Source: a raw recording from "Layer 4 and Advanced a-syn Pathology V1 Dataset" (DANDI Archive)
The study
The authors injected alpha-synuclein preformed fibrils, which seed Lewy-like aggregates, into mouse primary visual cortex (V1) and imaged neuronal calcium in vivo in layer 4 (3-6 months later) and, in other mice, at an advanced stage.

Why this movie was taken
It is one of many recordings collected to follow V1 activity after injection, not chosen for what it shows. Live Scnn1a-Cre:GCaMP8s mouse 1459, 3 months after injection; whether it got fibrils or was a control is not stated. Two-photon imaging of GCaMP8s, targeted mainly to layer 4 excitatory neurons; it brightens when they fire and does not label aggregates. The run is labelled DG, read as drifting gratings; stimulus times are not stored. Left: fluorescence. Right: dF/F in the same field against each pixel's 30th percentile in this clip, black 0% to white +84%; fine speckle is noise, embossed edges are motion. The clip is a 59.6 s excerpt (raw frames 586-1185 of 1500), 150 frames, each averaging 4 raw frames taken at 10 Hz (0.4 s per frame), so faster events are blurred. Frames were rigidly aligned (shifts up to 5 px) and smoothed; bleaching was not corrected. Scale not recorded; the picture may be rotated or mirrored.

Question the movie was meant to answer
Which cells in the field change in calcium signal during the run, when, how often, and separately or together?

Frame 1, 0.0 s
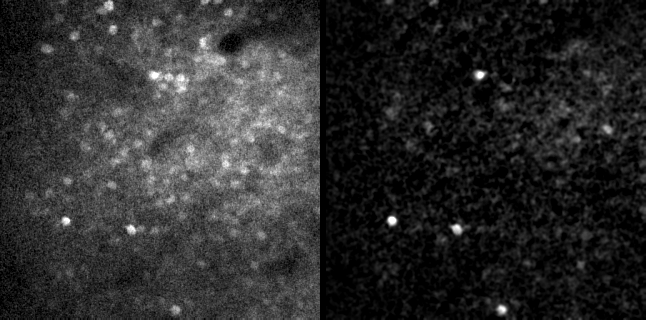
Excitatory neurons, mainly layer 4 of mouse V1, are firing sparsely as the excerpt opens. Four somata stand out strongly in dF/F: one at the end of a tight cluster near a dark profile, probably a blood vessel, and three well separated from it and from each other. A fifth, within the brighter neuropil, is weaker. Their calcium is already raised, so their onsets precede the clip, and one frame cannot show whether they fired together. The other cluster members are bright in raw fluorescence yet near baseline in dF/F, so resting brightness, which reflects expression and baseline calcium, is a poor guide to firing here.

In V1 generally, layer 4 cells receive thalamic input and pass it to other layers, and many prefer particular grating orientations or directions. Spikes open voltage-gated calcium channels, GCaMP8s binds the calcium entering the soma, and its signal outlasts the spikes. A faint dF/F haze in the neuropil probably reflects mild activity in dendrites and axons, or out-of-focus light.

The run tests which cells respond, and whether separately or together. Fibril-seeded synuclein could alter that, but aggregates are unlabelled and this animal's treatment is unknown, so sparse firing here says nothing about pathology.

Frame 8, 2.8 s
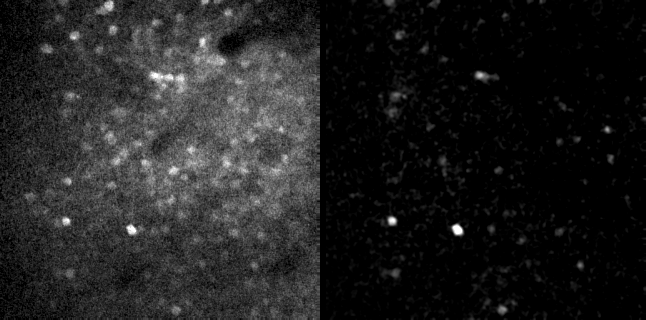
The active neurons are following separate time courses, so their overlap at the start was not one shared event. Of the well-separated pair, one cell dips and then climbs to the strongest dF/F in the field by about 2 s, consistent with renewed spiking, while its neighbour holds high and then eases. The third isolated cell strengthens slightly to 0.8 s and then fades, as expected when firing slows and calcium is pumped out of the cytosol. The cluster-end cell holds near 60% until 1.6 s, rises to about 74% by 2.4 s and then drops; the signal now reaching toward the adjacent soma may mean that this neighbour is also active. A soma in the neuropil's left margin makes a separate transient, strongest at 0.4 s and mostly gone by 2 s. Near the weaker fifth cell, another soma becomes faintly raised from 1.6 s.

The neuropil haze drops sharply in the last step. The pattern of somata is as sharp as in the frames just before, so a focal shift is not needed; a shared fall in neuropil calcium or a change in overall brightness fits better. The drop also shaves a little off every cell, and several new faint somata remain uncertain.

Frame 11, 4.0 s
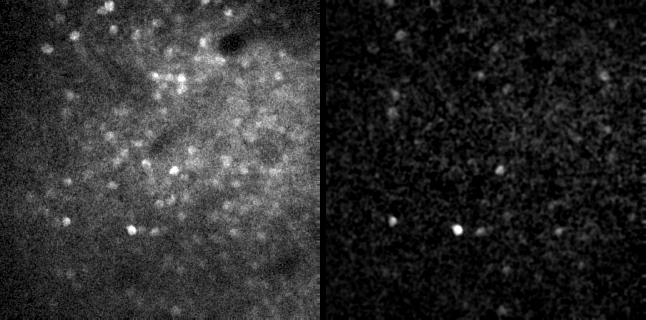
A neuron in the central neuropil produces the clearest new transient while the cluster-end cell quiets. The central cell is faint at 2.8 s, climbs to a peak at 3.6 s and is already dimmer by 4.0 s. GCaMP8s responds to a single spike well within one 0.4 s frame, so the stepwise climb probably reflects a short spike train, followed by calcium clearance once firing slows. The cluster-end cell fades steadily toward baseline, and the signal toward its neighbour disappears too, leaving that neighbour's activity unproven.

The strongest cell stays at the top of the display range, consistent with continued firing, while its paired neighbour eases slightly. A soma close to the strongest cell becomes weakly raised from 3.2 s. These staggered courses again point to separate activity.

The diffuse haze returns at 3.6 s while the somata keep the same positions and sharpness. That argues against a focal shift and leaves a shared swing in neuropil calcium or in overall brightness. In layer 2/3 of mouse V1, neuropil responds strongly to moving gratings and varies coherently over at least 200 µm (PMC5519560), but without stimulus times that cause is a guess here.

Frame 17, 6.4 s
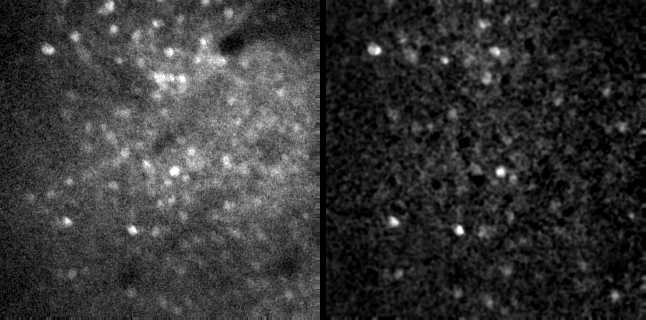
A neuron lying between the cluster and the vessel fires the clearest new event, while the well-separated pair trade places. The new cell emerges at 4.8 s, peaks by 5.2 s, holds through 5.6 s and then eases, probably a brief spike train followed by calcium clearance. In the pair, the neighbour jumps at 4.8 s and stays high at 5.2 s just as the strongest cell falls, and the strongest cell rebounds at 6.0 s while the neighbour declines. One such exchange suggests separate drive, perhaps different stimulus preferences, but does not show inhibition between them. A soma in the lower neuropil makes a smaller transient from 4.4 s that is nearly gone by 6.0 s.

At 6.4 s an isolated upper cell, the central cell and several others brighten together. Their profiles smear and dark patches appear beside them, so brain movement probably contributes and this is not yet evidence of synchronous firing.

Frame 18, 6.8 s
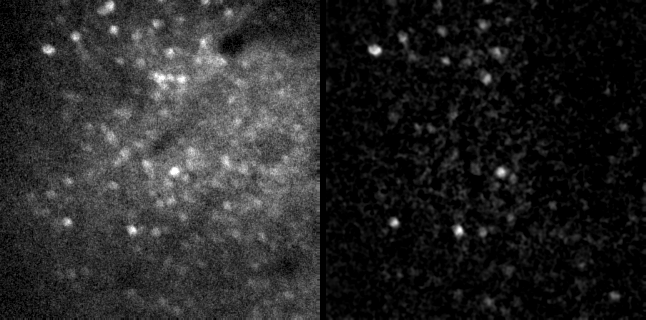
At least two of the neurons that brightened at 6.4 s, the isolated upper cell and the central cell, were probably firing. Both stay compact and well above baseline as the surrounding haze collapses, which movement alone would be unlikely to produce. This strengthens the case for activity in these cells, but overlap across two 0.4 s frames does not establish synchronous spiking. Their signal could be continued firing or calcium still clearing from an earlier burst.

The other members of that group do not behave alike. A soma between the cluster and the upper edge dims markedly, and a smaller one beside it weakens, while a soma at one end of the cluster holds a moderate signal. The well-separated pair are both still active. Two somata near the upper edge become weakly raised, but one frame cannot separate a new response from a focus change.

Weak signals across the right-hand neuropil fade together with the haze, so a small focal shift explains them at least as well as a fall in network activity.

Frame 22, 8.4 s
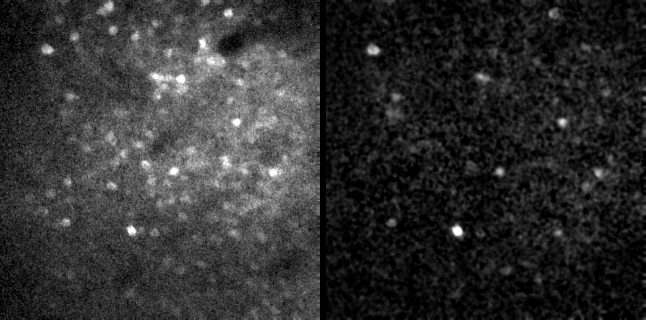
Two neurons in the right-hand neuropil become active one after the other, while the well-separated pair diverge. The first is faint at 7.6 s, clear by 8.0 s and still raised at 8.4 s. The second is only weak at 8.0 s, then stands out at 8.4 s. Both exceed the returning haze and are compact, and the surrounding tissue holds still, so spiking is the likeliest cause. Their overlapping signals but staggered rises argue against one synchronous event.

In the pair, the strongest cell stays near the top of the display range from 7.2 s, consistent with sustained spiking, while its neighbour fades and remains weak. The central and isolated upper cells drop by 7.2 s, level off above baseline and begin to climb again by 8.4 s, so both probably fire at a lower rate and then pick up. The soma at the cluster end farther from the vessel peaks at 7.6 s and eases. An upper-edge soma brightens only at 8.4 s, so its activity is unconfirmed.

The field-wide haze reaches its low at 7.2 s, after the movement of 6.4-6.8 s has settled, so that movement alone does not explain it; a shared fall in neuropil calcium or in brightness is at least as likely.

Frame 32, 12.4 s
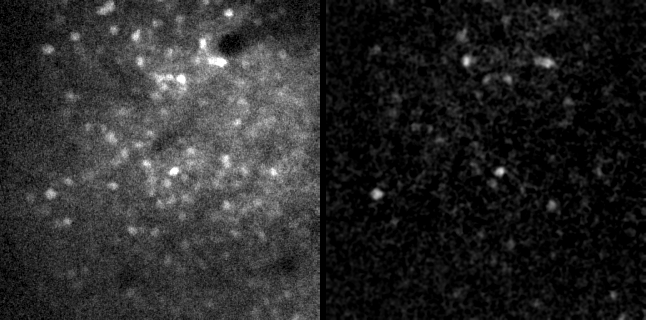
The set of firing neurons largely turns over here. The strongest cell, sustained since about 7 s, stays high through 10.4 s, then falls steeply and is close to baseline by 12.4 s. Spiking probably slowed or stopped near 11 s, letting calcium clear. The two right-hand neuropil neurons also decay, one from 8.4 s and the other after 9.2 s. The isolated upper cell fades, briefly recovers at 11.2 s, then falls silent.

The cluster-end cell nearer the vessel makes its own transient, peaking at 9.6-10.4 s. The upper-edge soma left unconfirmed at 8.4 s rises further at 9.2 s and stays compact at 9.6 s, so it probably fired too. A soma beside the elongated dark streak is raised from 9 s and peaks at 10.0 s.

By 12.4 s three cells have built up: an isolated lower neuron, faint at 11.6 s, one above the cluster, and one abutting the vessel on its neuropil side, raised since 10.8 s. The central cell remains active throughout. Their shared rise is compatible with common drive. A change of grating could recruit a different set, but without stimulus times that is a guess; passing haze makes the weaker changes uncertain.

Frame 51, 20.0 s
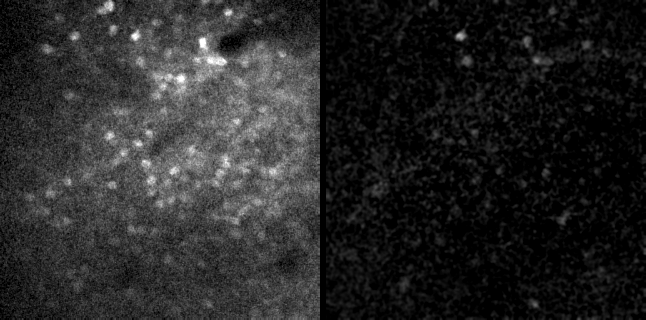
One neuron between the cluster and the upper edge keeps its calcium high while other active cells drop out sooner. It is faint at 12.4 s, strong by 13.6 s and high through 17.6 s, then eases to a moderate level by 20.0 s. The signal far outlasts a single GCaMP8s transient, so sustained or repeated spiking is likely.

The cell above the cluster and the one abutting the vessel stay raised to about 14.5 s and then decline, and the isolated lower neuron decays gradually to a weak signal by 16.0 s. A soma at the upper edge fires a clear transient peaking at 14.4 s. The central cell instead fires in separate episodes: it is nearly at baseline by 14.8 s, stands out again at 17.6 s, well above a passing haze, and fades by 20.0 s. The cluster-end cell nearer the vessel makes another short transient around 13.6 s. A soma some way from the streak, on the side away from the vessel, brightens at 14.4-14.8 s and is weak by 17.6 s.

These mismatched courses again favour separate activity. By 20.0 s few cells are clearly active, but without stimulus times this lull cannot be tied to a gap between gratings.

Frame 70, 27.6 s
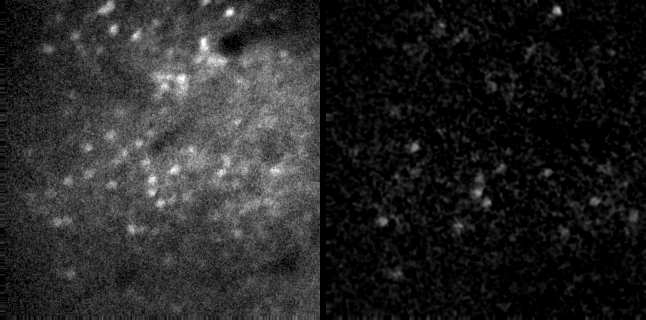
The lull ends as two upper neurons build large calcium signals, one ahead of the other. A cell beside the vessel profile jumps in a single step at 22.0 s, dips around 23 s while the whole field is dim, is strong again from 24.0 s through 25.2 s and falls near baseline by 27.6 s. The upper-edge soma stays modest from 21.2 s, then jumps to the top of the display range at 24.0 s and is still raised at 27.6 s. Sustained spiking probably drives both, and their overlap allows shared input, but the 2 s lead argues against one synchronous onset.

Others fire more briefly and in turn: a soma at the end of the dark streak at 21.6-22.4 s, then one in the lower central neuropil at 24.0 s, then its close neighbour, strong from 24.8 to 26.8 s. Two right-hand cells stand out at 24.0 s and fade by 25.2 s. An isolated upper neuron fires clearly at 26.0 s. The long-active cell between cluster and upper edge fluctuates, recovers to a moderate level at 25-26 s and then drops to baseline.

From 26.4 s new somata appear toward the left, but the tissue moves most at 27-28 s, so displacement may reveal some of them.

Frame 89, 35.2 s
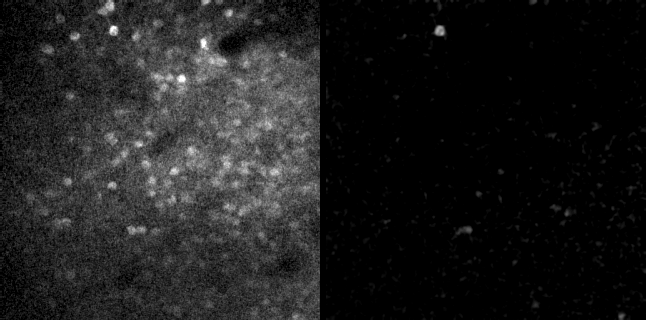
A mixed group of neurons becomes active around 28.8 s, then drops out at different rates. In the central neuropil, the central cell stays strong from 28.8 to 32.8 s, consistent with sustained spiking, while its neighbour toward the right-hand neuropil fades by 32.8 s. Activity shifts within the cluster: a member on the side away from the vessel leads at 28.8 s, others show at 30.0 s, and the vessel-side end cell stands out at 32.8 s. The neuron that was strongest through the first 10 s fires again at 30.0-30.8 s and then decays, a much shorter episode than its first and without its old paired neighbour, which reaches only a weak signal. Shared drive may have recruited some of these cells together, but the tissue is still settling from its 27-28 s displacement, so movement may add to their apparent overlap.

By 35.2 s the isolated upper neuron that fired at 26.0 s has a clear new signal while nearly all others are at baseline. Background drops across the field too, yet the somata keep their usual sharpness and positions, so focus is not the cause. A fall in neuropil calcium or in overall brightness could hide weak activity, so this is not proof of network silence; the upper cell's rise against that drop makes firing likely.

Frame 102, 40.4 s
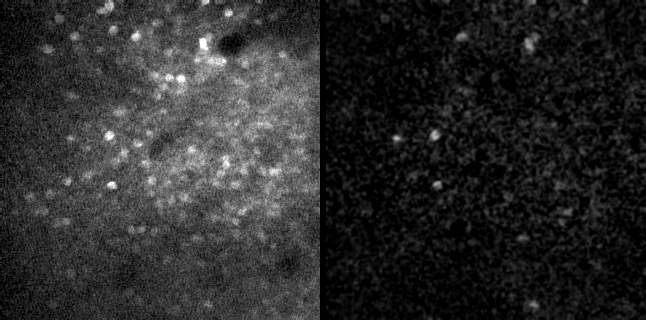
Firing passes from one upper neuron to a different one close by, then to a scattered handful of others. The isolated upper neuron loses most of its signal by 36.0 s and stays low after the field-wide background returns at 36.4-36.8 s, so its burst probably did end. Background falls and returns while the somata keep the same sharpness, so a change in shared neuropil calcium or in overall brightness is a better account of the darkness than a focal shift; the movie cannot separate the two.

The nearby upper neuron, the same one that stayed active from 13.6 to 17.6 s, is clear by 36.8 s and then eases slowly. An isolated soma on the far side of the dark streak from the vessel climbs from faint at 36.4 s to the top of the display range at 38.8 s, then decays, consistent with a spike train followed by calcium clearance. The bright vessel-side cell is raised from 37.6 s and strongest at 39.6-40.4 s.

Two compact somata left of the streak stand out by 40.4 s. Both exceed the haze, so they may be starting to respond together, but so few frames cannot establish synchrony.

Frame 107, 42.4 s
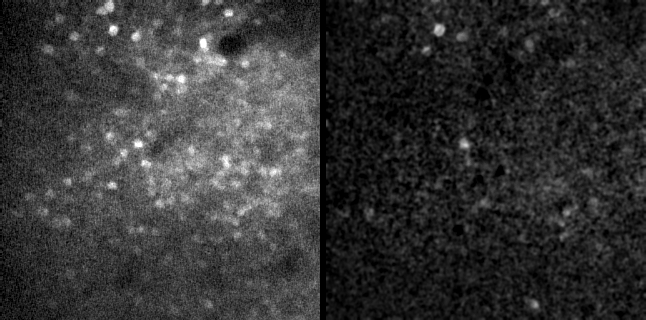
Firing moves through several small groups of neurons, each active for a second or two. The two compact somata left of the streak, newly raised at 40.4 s, fade without building further, while the isolated soma that peaked at 38.8 s subsides more gradually; all three are weak by 42.4 s. The two new ones overlapped, but probably as brief spike bursts, and 0.4 s averaging cannot show whether their spikes were synchronous.

In the lower right-hand neuropil, a soma rises at 40.8 s, peaks at 41.2-41.6 s with weaker signal from an adjoining one, then decays. As it fades, the soma at the end of the streak, the one that fired at 22 s, appears at 42.0 s and stays raised at 42.4 s. The isolated upper neuron, faint from 41.6 s, jumps at 42.4 s for a third episode after those at 26.0 and 35.2 s, while a smaller signal near it also rises. Both strong cells brighten in raw fluorescence too and far exceed the mild returning haze, so spiking is likely. The vessel-side cell declines gradually, whereas an isolated neuron near the lower edge stays raised throughout.

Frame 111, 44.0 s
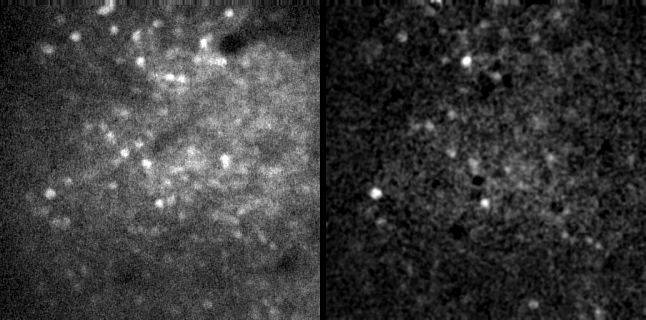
Firing moves to three widely separated neurons, which are all strong by 44.0 s as the previous set falls silent. The cell above the cluster and the isolated lower-left neuron are both faint at 43.2 s, clear at 43.6 s and near the top of the display range by 44.0 s. These are the two that also rose together near 12 s, which strengthens the case for some shared drive, perhaps a common stimulus, though two occasions cannot settle it and do not show synchronous spikes. A soma in the lower neuropil, at a moderate level from 42.8 s, jumps to a strong signal in the last step. All three also brighten in raw fluorescence, so spike trains are likely.

The earlier cells drop out in turn: the streak-end soma is weak by 43.2 s, and the strong upper neuron fades over about a second. A different soma, lying beside the streak farther into the neuropil, is moderately raised from 42.8 s.

Several small somata left of the streak brighten at 44.0 s, but the haze climbs to its highest level so far and the brain moves in that frame, so their firing is unconfirmed. Two of the main rises began before that movement; the lower soma's jump coincides with it.

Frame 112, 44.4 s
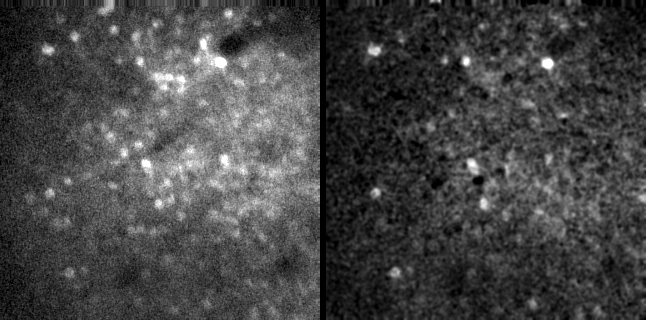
The whole field brightens to its highest level of the excerpt so far, about 15% above its usual median, as firing passes to another scattered set of neurons. The diffuse signal rises proportionally more than the contrast of the somata, so increased neuropil calcium probably contributes, but the brain is also at its largest displacement, and an overall brightness change cannot be excluded. In mice, running or arousal often brings movement and broad cortical activation together; behaviour was not recorded here, so this is a guess.

A cell abutting the vessel on its neuropil side, last clearly active at 11-15 s, jumps within one 0.4 s step to the top of the display range and becomes the brightest soma in raw fluorescence, probably a fast spike burst. It is not the vessel-side cell of 40.4 s. The isolated upper-left neuron and one near the lower left also rise, and the soma beside the streak strengthens.

Of the three strong at 44.0 s, the lower-left neuron loses about a third of its signal, while the lower neuropil soma and the cell above the cluster dim only slightly.

Movement may exaggerate some steps, especially for the soma beside the streak, which has a dark patch next to it. Most of the small somata left of the streak weaken at once, making movement a likelier cause of their brightening.

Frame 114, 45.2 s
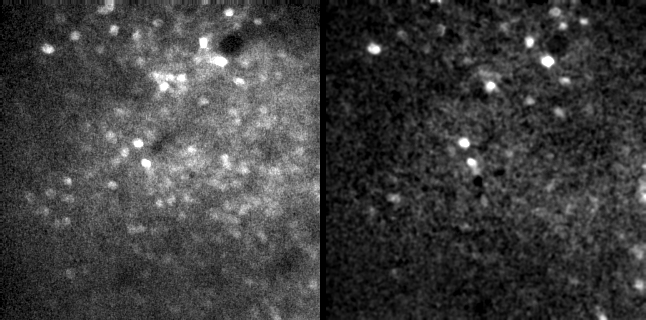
Firing spreads to the widest group of neurons so far as the last of the 44.0 s set falls. The vessel-side cell that was raised at 40.4 s and a cluster member away from the vessel both jump by 44.8 s and are near the top of the display range by 45.2 s. The streak-end soma, which fired at 22 and 42.4 s, follows: it is moderate at 44.8 s and at the top of the range one step later, probably a spike burst. The upper-left neuron strengthens. The cell abutting the vessel stays at the top of the range, so its jump at 44.4 s was followed by continued firing or by calcium still clearing.

The cell above the cluster, the lower neuropil soma and the lower-left neurons all fade. These staggered rises and falls, each about one step apart, allow strong shared drive but not a single synchronous event.

The field-wide brightness eases only slightly and stays far above its usual level, so the broad activation persists. The brain remains displaced, and the dark patch beside the streak-side soma suggests that displacement adds to its signal; weak somata near the right-hand edge remain uncertain.

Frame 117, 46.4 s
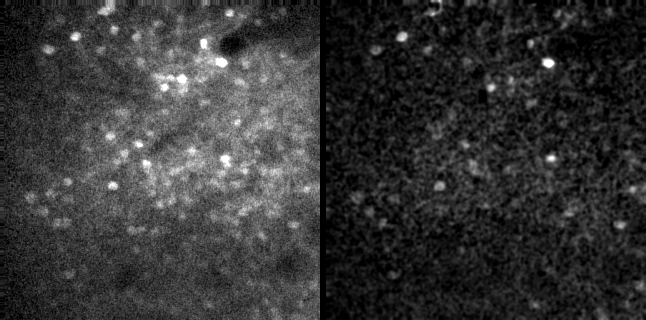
The burst around the dark streak subsides while other neurons build. The streak-end soma falls from the top of the display range to less than half of that by 46.4 s, and the streak-side soma declines to about half its signal over the same time. Such falls fit brief spike bursts followed by calcium clearance, though the weakening of the dark patch means returning position may contribute to the streak-side loss.

A central neuropil soma, moderately raised near 44 s and weaker at 45.2 s, climbs at 45.6 s to a strong signal at 46.0 s and holds it, probably a short spike train. The upper-left neuron fades as its close neighbour builds steadily through 46.4 s; this exchange suggests separate drive, not proven inhibition. The cluster member and the vessel-side cell that rose at 44.8 s decline gradually, whereas the cell abutting the vessel stays near saturation, favouring continued firing over slow clearance.

The field-wide brightness now falls back, as expected if broad neuropil activity is ending, though brightness or movement could do the same. Somata at the lower left and lower right stand out only around 46 s, while the tissue is still displaced, so their firing is unconfirmed.

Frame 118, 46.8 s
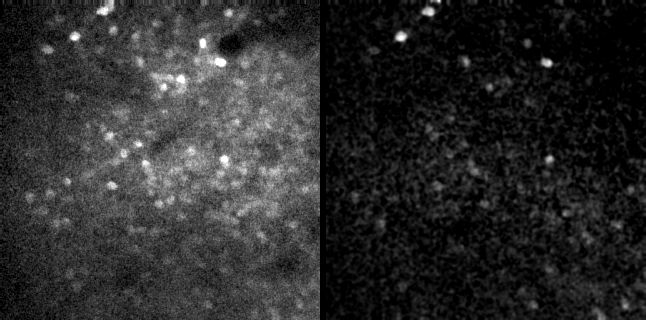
The upper neurons keep building while the rest of the active set weakens. The neighbour of the upper-left cell climbs further toward the top of the display range, so its spiking probably continues, whereas the upper-left cell itself is down to a trace. The cell above the cluster, which peaked at 44.0 s, rises again against a falling background, making a second burst likely. A soma at the upper edge, the one that fired at 14.4 s rather than the one active at 24 s, also jumps, but it lies at the frame border beside an edge artefact, so movement could explain part of that.

The central neuropil soma dims after about a second, and the cluster member falls too, consistent with slowing spikes and calcium clearance. The cell abutting the vessel, near saturation until 46.4 s, now loses about a third of its signal.

The field-wide brightness returns close to its usual level, which deepens all these falls somewhat. The lower-left and lower-right somata questioned at 46.4 s fade at once, leaving their firing unsupported.

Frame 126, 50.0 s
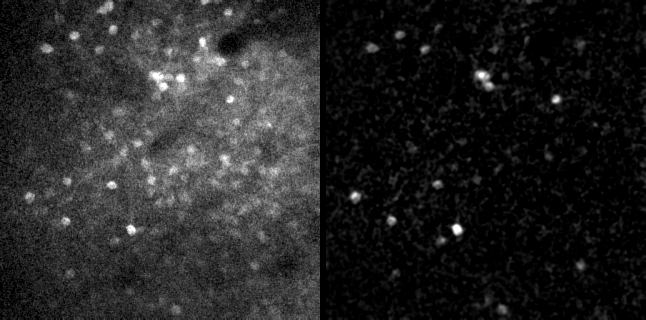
Firing moves from the upper field to the far side of the cluster and to scattered lower neurons, and much of the opening set becomes active again. The upper neuron that was strongest saturates at 47.2 s and then falls to a moderate level, the cell above the cluster fades after its own 47.2 s peak, and the cell abutting the vessel and the central neuropil soma decay to near baseline by 50.0 s, as expected when spiking slows and calcium is cleared.

In the lower field, one member of a close pair leads at 48.8 s but fades as the other climbs and nears the top of the display range by 50.0 s. That second cell is the strongest neuron of the first 10 s. Its old well-separated partner, the cluster-end cell away from the vessel and the isolated neuron near the lower edge, all bright at 0.0 s, rise again alongside it, more than expected if each cell's timing were independent of the others. Common drive, perhaps a repeated stimulus, could recruit the same set; stimulus times would be needed to tell.

Adjoining cluster members away from the vessel rise together while the vessel-side end stays near baseline, so the cluster is not recruited as a unit. An isolated cell below the vessel appears by 49.6 s and strengthens, and a left-hand neuron builds from 48.4 s. The strongest somata also brighten in raw fluorescence as the haze drops, so firing is likely.

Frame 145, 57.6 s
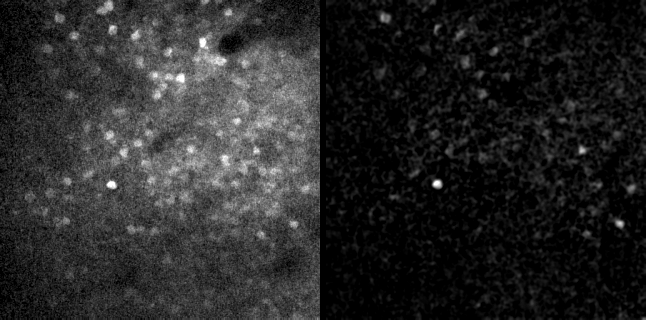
Firing narrows from the cluster and lower neurons to one strongly active cell, then adds a few at the right. The lower neuron that dominated the opening stays high through 53.2 s, suggesting sustained spiking, then decays to near baseline by 56.4 s. The left-hand neuron has already lost most of its signal by 51.2 s, while the far-side cluster members and the cell below the vessel fade later. A separate soma just beyond the cluster and an upper-left neuron stand out at 53.6 s, then weaken.

The isolated neuron left of the streak, which last peaked at 38.8 s and was only moderately raised at 50 s, is strong by 55.2 s, reaches the top of the display range at 56.0-57.2 s and stays high, probably through continued spiking. A lower-right neuron is strong by 56.4 s and lower at 57.6 s, whereas a right-hand neuropil soma builds gradually from 55.2 s. Their different courses again favour separate activity.

The background dims field-wide from about 51 to 53 s, to roughly 17% below its usual level, while the somata keep their pattern and a few stay bright. As at 35.2 s, this fits a fall in shared neuropil signal or in overall brightness better than a focal shift, and it is not evidence of network silence. The right-hand haze at 56.4 s could be neuropil activity or a brightness change.

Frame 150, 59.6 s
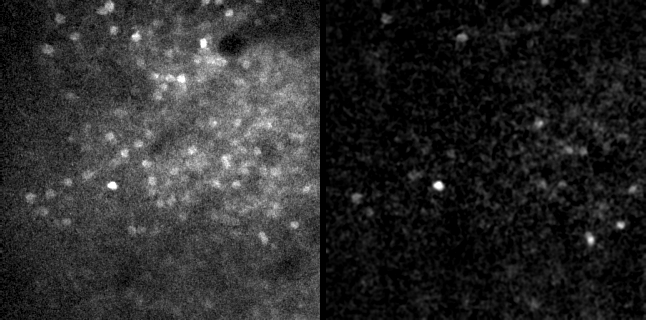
One neuron sustains its firing to the end of the excerpt while activity shifts among a few cells around it. The isolated cell left of the streak stays high throughout, between about 64% and 83% dF/F for more than 4 s in all, so repeated spiking is far likelier than slow calcium clearance. The lower-right neuron also stays raised, and its close neighbour, faint until 58.4 s, builds to surpass it by 59.6 s. That neighbour's profile lengthens in raw fluorescence too, so a second, adjoining soma or a focal shift may contribute.

An upper neuron jumps at 58.4 s and then eases, probably after a short spike burst, and a lower-left soma peaks at 58.8 s and fades. In the right-hand neuropil the earlier soma weakens as one beside it becomes raised from 58.8 s, and another appears at 59.2 s.

Over the whole minute, activity is sparse and mostly staggered, with cells firing in brief or sustained episodes. The exceptions are the broad activation at 44-46 s and the return near 50 s of the set that opened the excerpt, both of which suggest shared drive. None of this establishes spike synchrony, grating tuning or a synuclein effect.

